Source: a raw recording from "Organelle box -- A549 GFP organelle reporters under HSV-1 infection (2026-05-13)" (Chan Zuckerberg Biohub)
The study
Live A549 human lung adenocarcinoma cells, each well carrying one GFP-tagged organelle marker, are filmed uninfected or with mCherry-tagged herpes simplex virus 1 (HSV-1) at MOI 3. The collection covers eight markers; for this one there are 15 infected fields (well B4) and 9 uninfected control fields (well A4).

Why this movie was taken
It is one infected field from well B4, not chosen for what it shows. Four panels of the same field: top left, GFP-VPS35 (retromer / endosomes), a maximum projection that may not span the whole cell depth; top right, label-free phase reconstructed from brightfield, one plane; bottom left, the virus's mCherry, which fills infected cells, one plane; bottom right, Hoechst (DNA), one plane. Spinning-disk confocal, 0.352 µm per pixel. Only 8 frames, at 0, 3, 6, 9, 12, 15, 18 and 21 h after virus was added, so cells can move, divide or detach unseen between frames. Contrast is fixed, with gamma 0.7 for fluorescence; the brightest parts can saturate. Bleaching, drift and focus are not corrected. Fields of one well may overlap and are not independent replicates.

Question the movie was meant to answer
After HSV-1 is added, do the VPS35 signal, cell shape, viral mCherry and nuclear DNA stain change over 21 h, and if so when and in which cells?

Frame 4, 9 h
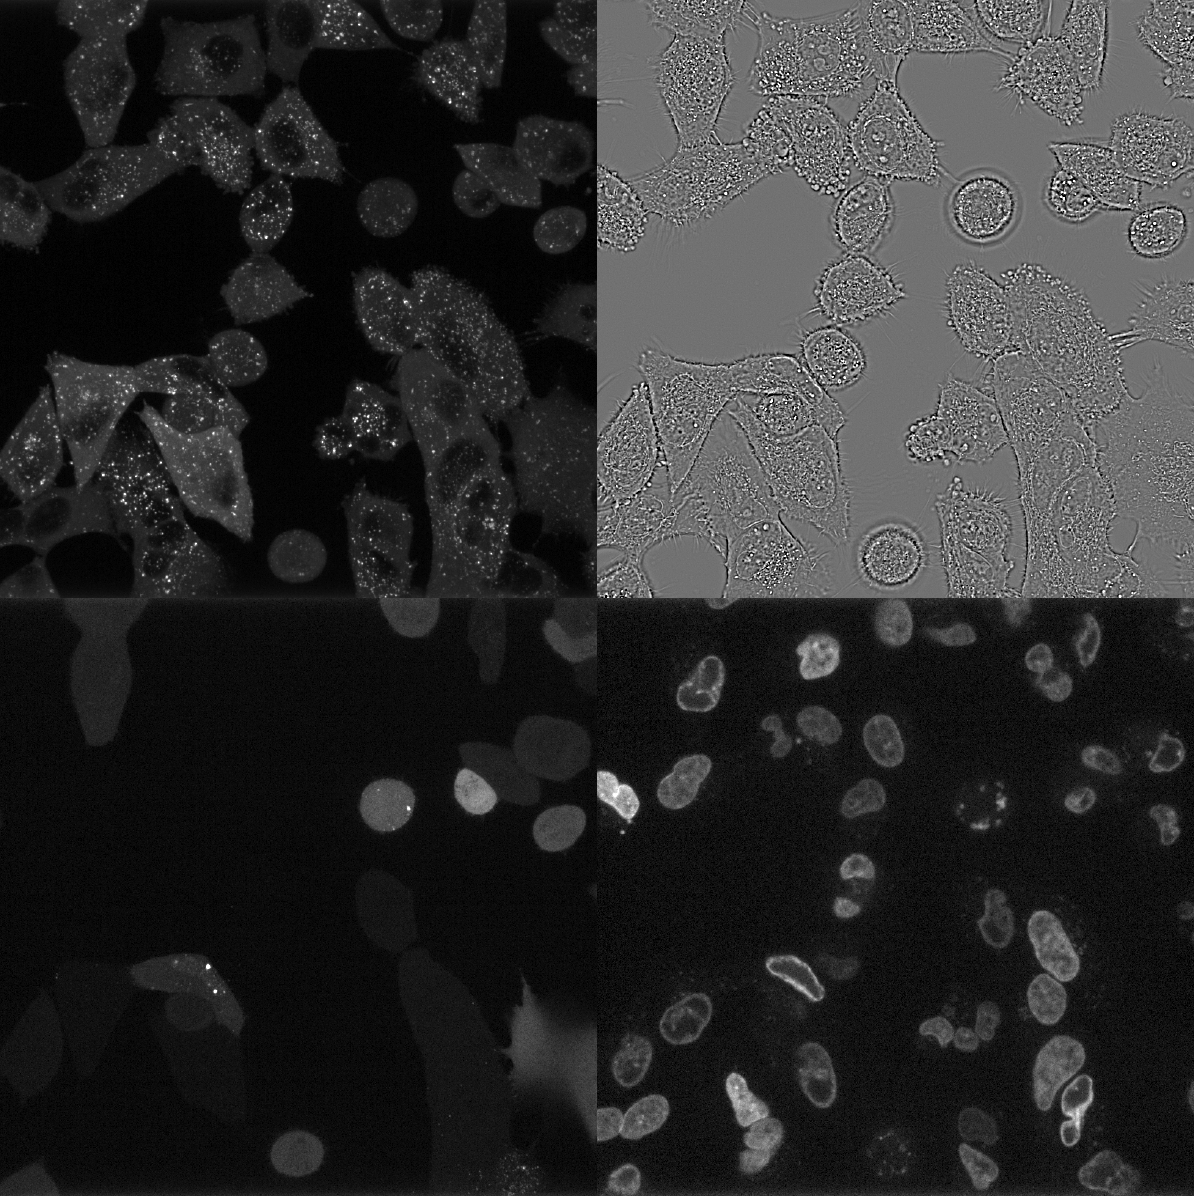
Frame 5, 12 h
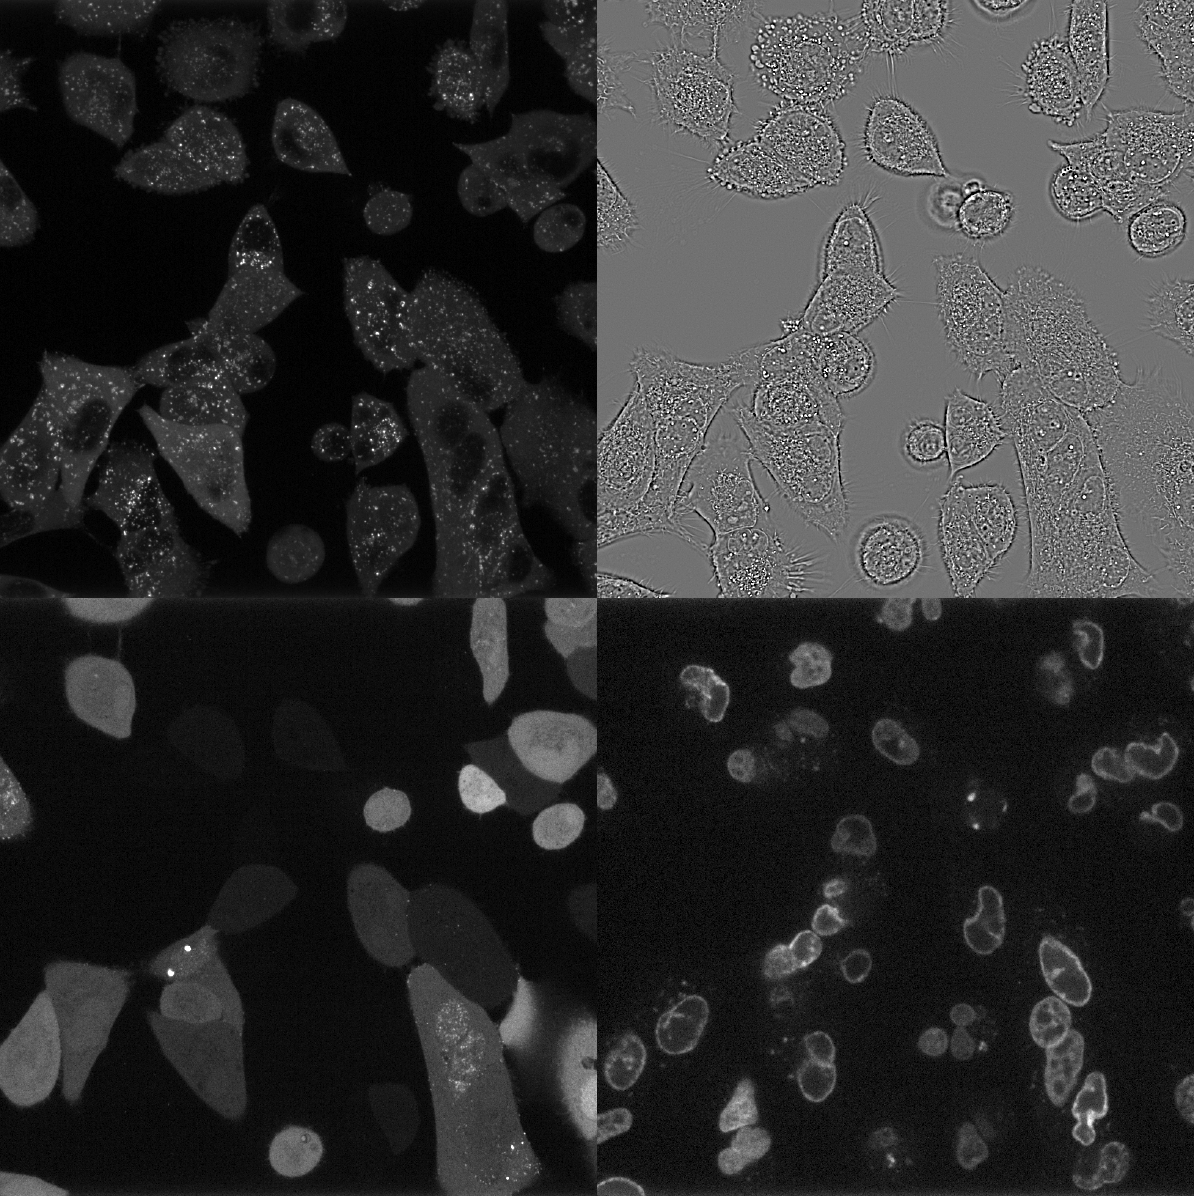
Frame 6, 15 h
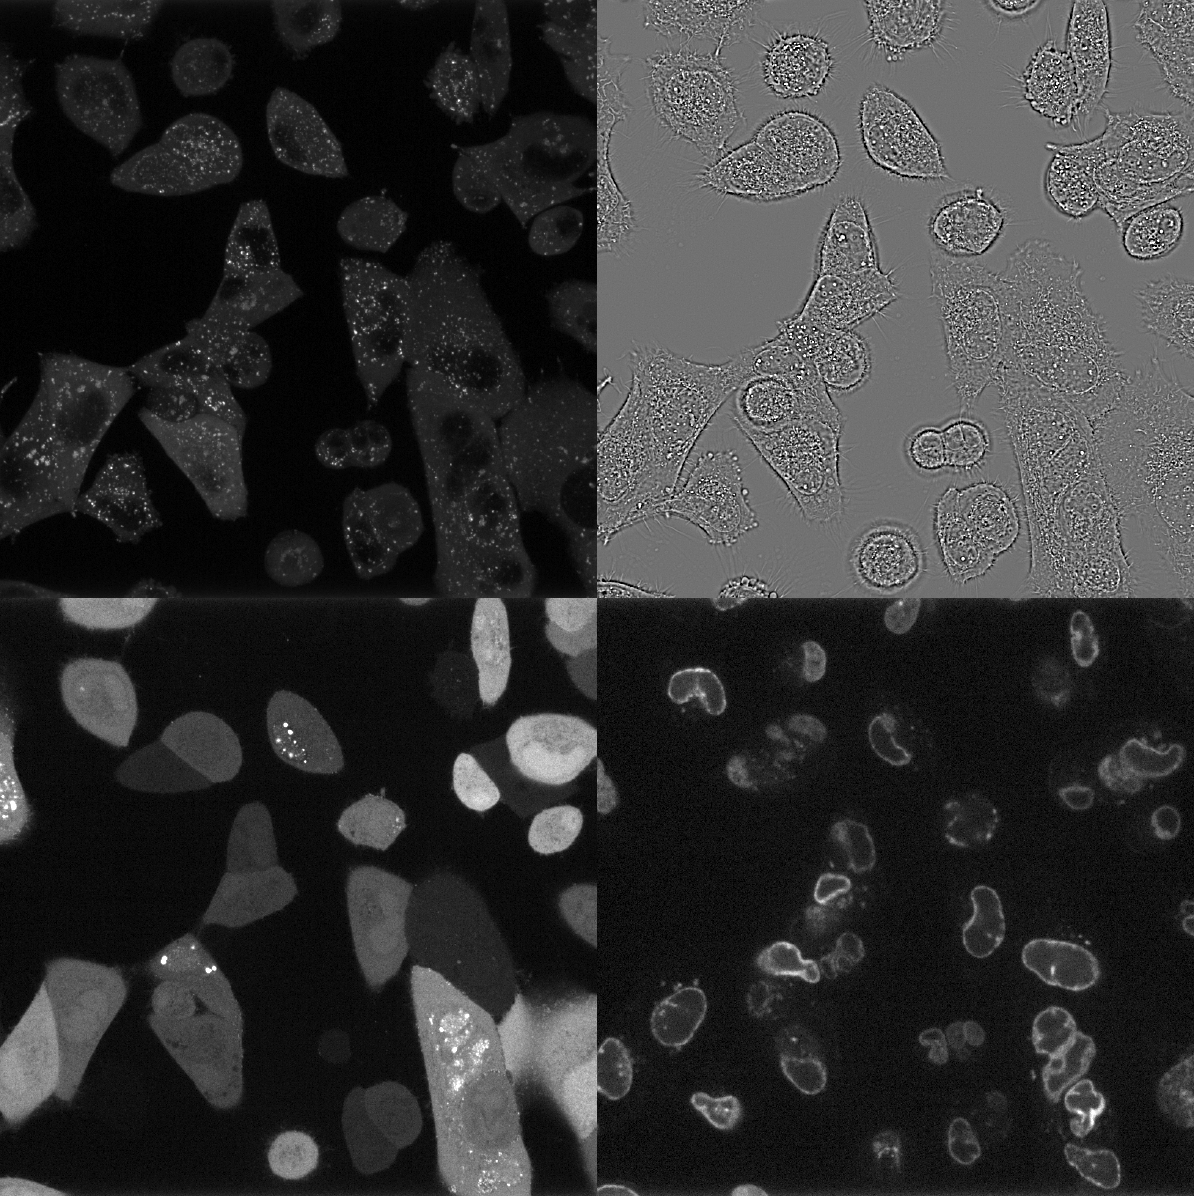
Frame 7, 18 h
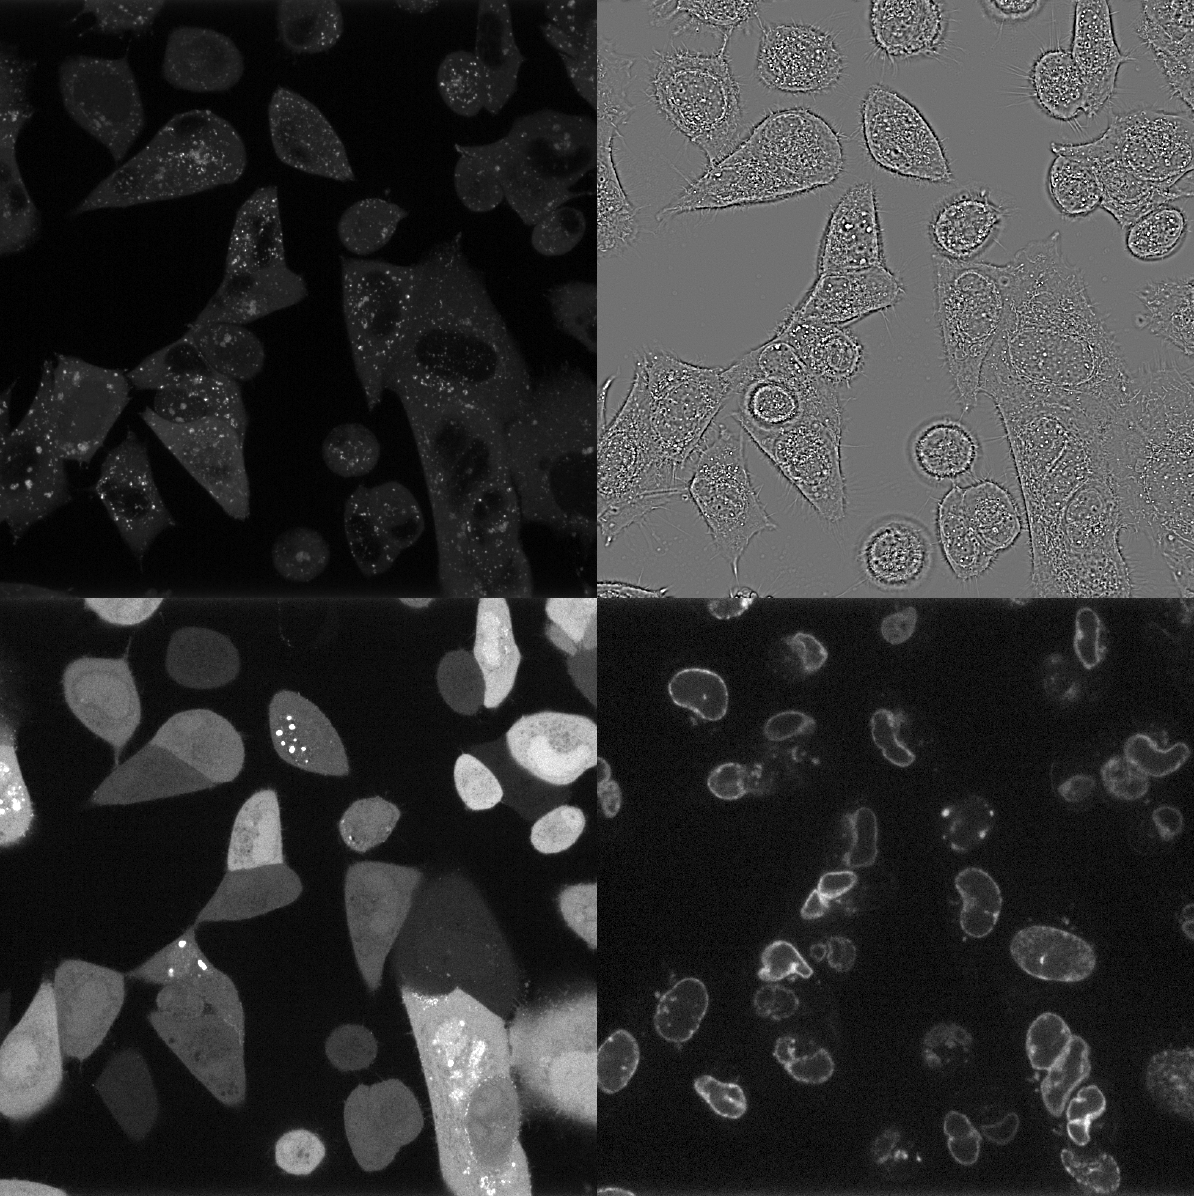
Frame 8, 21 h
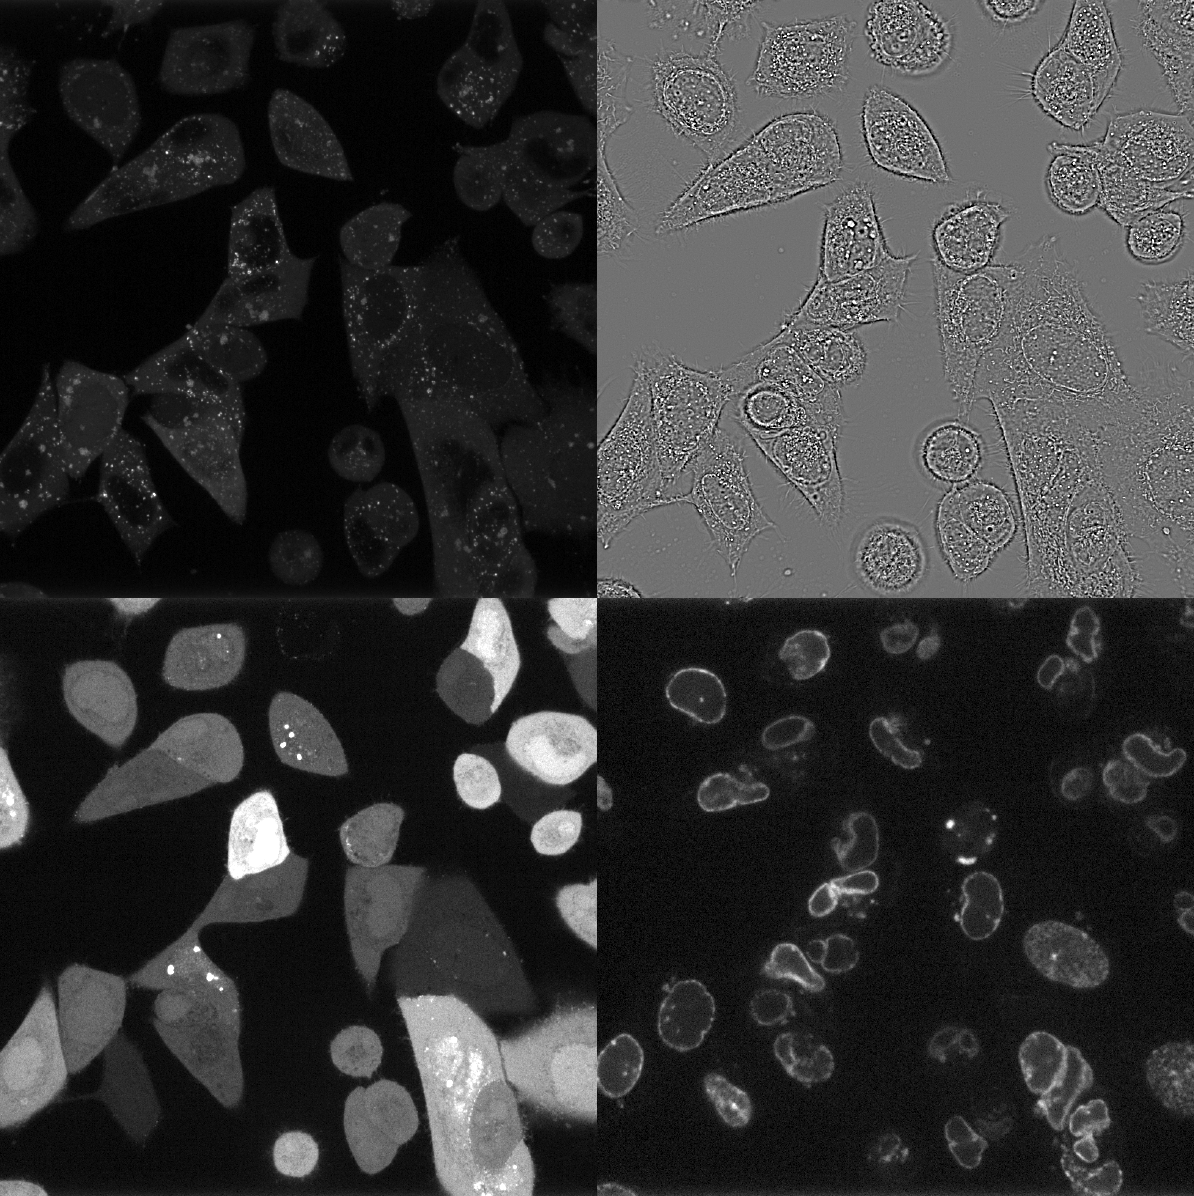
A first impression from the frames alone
A cell with no clear diffuse mCherry is outlined by a ring of tiny mCherry specks. Seen: at 18 h and more clearly at 21 h, a broken ring of faint mCherry specks encircles an almost dark interior. Phase and VPS35 show a cell at that place. The notes do not describe it, and nearly every neighbour is diffusely positive. Inference: mCherry-bearing particles released by neighbours may be sticking to the surface of a cell that does not express virus itself, which could be a resistant cell or one just before secondary infection. If the mCherry is carried on virions, the ring would show late virus release directly. Alternatives are debris, membrane fragments, or peripheral endosomes holding captured mCherry. The signal is close to background.

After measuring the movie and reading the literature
Red specks edge a cell without viral red
Late in a herpes infection, one cell that had not filled with the virus's red marker gathered tiny red dots, mostly along one side of its edge; what the dots are, and whether that cell was already infected, remains untested.

By 21 h most cells in this field are full of the virus's mCherry. One, at the top margin, is not, and dots of mCherry gather along its edge. That is seen. What the dots are, where they came from and whether the cell is infected cannot be tested with one mCherry plane every 3 h and an unnamed construct.

The dots are real. None was found at 12 h, two at 15 h, six at 18 h and 17-19 at 21 h, with signal up to 28 times the noise. At 21 h the cell carries 5.0 per 1,000 pixels, against 0-2.3 in six other dark or dim regions of the infected fields, and about 130 times the density of cell-free ground; at 18 h, however, one of eight other regions was denser. Two uninfected fields show at most one per frame from 9 h. The dots do not match VPS35 puncta.

The reader's picture needs narrowing. Two cells are pressed together. The dots mainly line the left one, whose interior is at background at 18 h and at most a trace above it at 21 h. Edge bias holds for the left part, a limit I chose after looking; for the whole pair at 21 h it is not significant at most outlines. A single optical section through a speckled surface would itself look like a ring.

Whether the cell is untouched is open. It rounded by 12 h. Its Hoechst rim/centre ratio climbs from 0.77 to 1.36, and 1.36 is matched by 1 of 208 control nuclei. But my earlier claim that it left the control range at 12 h failed when one mask was used for all nuclei: values to 18 h lie inside it, and a looser mask leaves even 21 h only just outside. I put prior infection or damage at about 0.6 and do not exclude a resistant or soon-to-be-infected cell.

Particles shed by neighbours and held at the margin fit best, about 0.45; the cell's own egress sites follow, about 0.22. Against capture, two other red-dark cells close to bright ones had no dots.

The nearest opened paper, PMC10883806, shows HSV-1 particles gathering at cell edges and passing to an uninfected neighbour; PMC11406995 and PMC9241892 show particles staying at the surface or edge of infected cells. What remains is one cell, with no comparable case in three other infected fields: modest, and of a known kind.

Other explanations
1. The cell's own virus products at its cortex, with very low or late reporter (about 0.22). For: peripheral egress sites are known; possible trace of diffuse red at 21 h. Against: no diffuse mCherry at 18 h, although this marker fills infected cells.
2. Resistant, or uninfected just before secondary infection, decorated by released virus (the reader's favoured reading; about 0.2; it shares the external source of the best explanation and differs only in the state of the cell). For: no diffuse mCherry; nucleus within control range to 18 h. Against: rounded by 12 h; nucleus outside most controls at 21 h. Not excluded.
3. Captured mCherry in endosomes, or autofluorescent granules of a dying cell (about 0.1). For: interior specks at 21 h. Against: no VPS35 match, though VPS35 marks only some endosomes; granules of a dying cell were not tested.
4. Noise, hot pixels or bleed-through (below 0.03). Against: SNR up to 28, three successive frames, absent in late controls.
Could processing have made it? mCherry is a single plane, not a projection or average. Such a plane turns a speckled surface into a ring, so the ring shape may simply be the section. GFP is a maximum projection, so its outline can be wider than the cell in the mCherry plane and edge distances are approximate. Gamma and size reduction can make faint dots look stronger but would not place them on one cell in successive frames.

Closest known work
Nearest: PMC10883806 (passages opened). HSV-1 particles accumulate at the periphery of Vero cells, and a cluster is transferred at about 14 hpi to an uninfected cell that later becomes infected. Same: peripheral puncta, and a recipient lacking viral fluorescence. Differs: tagged capsid and envelope and minute-scale imaging; here A549, unknown construct, transfer not seen.
PMC11406995 (passages opened): particles stay attached and largely immobile after exocytosis. Differs: they belong to the productive cell.
PMC9241892 (passages opened): incoming alphaherpesvirus particles gather at the periphery of already infected cells. Differs: deliberate second high-dose inoculum; here infection is uncertain.
PMC6832731 (passages opened): chromatin margination in HSV-1 infection with live Hoechst; also notes condensation in preapoptotic uninfected cells.
PMC6570482 (passages opened): reporter-negative, abortively infected cells are common.
PMC5742154 (abstract only): light particles are released alongside virions.
Left as new: only this single unexplained instance in A549.

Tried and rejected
Withdrawn: 'nuclear rim/centre above controls from 12 h, before the first specks'. The first comparison used 23 controls at 21 h with a different mask from the target; with one mask for all, the control 95th percentile is 1.25 and the target exceeds it only at 21 h.
Seven red-dark nucleus measurements at 15-21 h in infected fields have ratios 1.03-1.41, mostly within controls and possibly repeating the same cells, so no claim about reporter-dark cells as a class is made.
Field-wide counts in dark cells: unusable, because dim positive texture is counted (115 at 9 h in B4_4).
0 h specks as a sign of labelled inoculum: 12, 14, 8, 14 in infected fields against 3 and 1 in controls, but 5, 7, 4, 5 of them are also bright in GFP or Hoechst; one well per condition. Suggestive only.
Edge specks on bright cells: glow and retraction fibres prevent a fair count.
Closed-ring claim: not supported.
An earlier count gave 1, 1 and 2 specks on three other dark cells; with a mask excluding bright neighbours it is 0, 0 and 1.

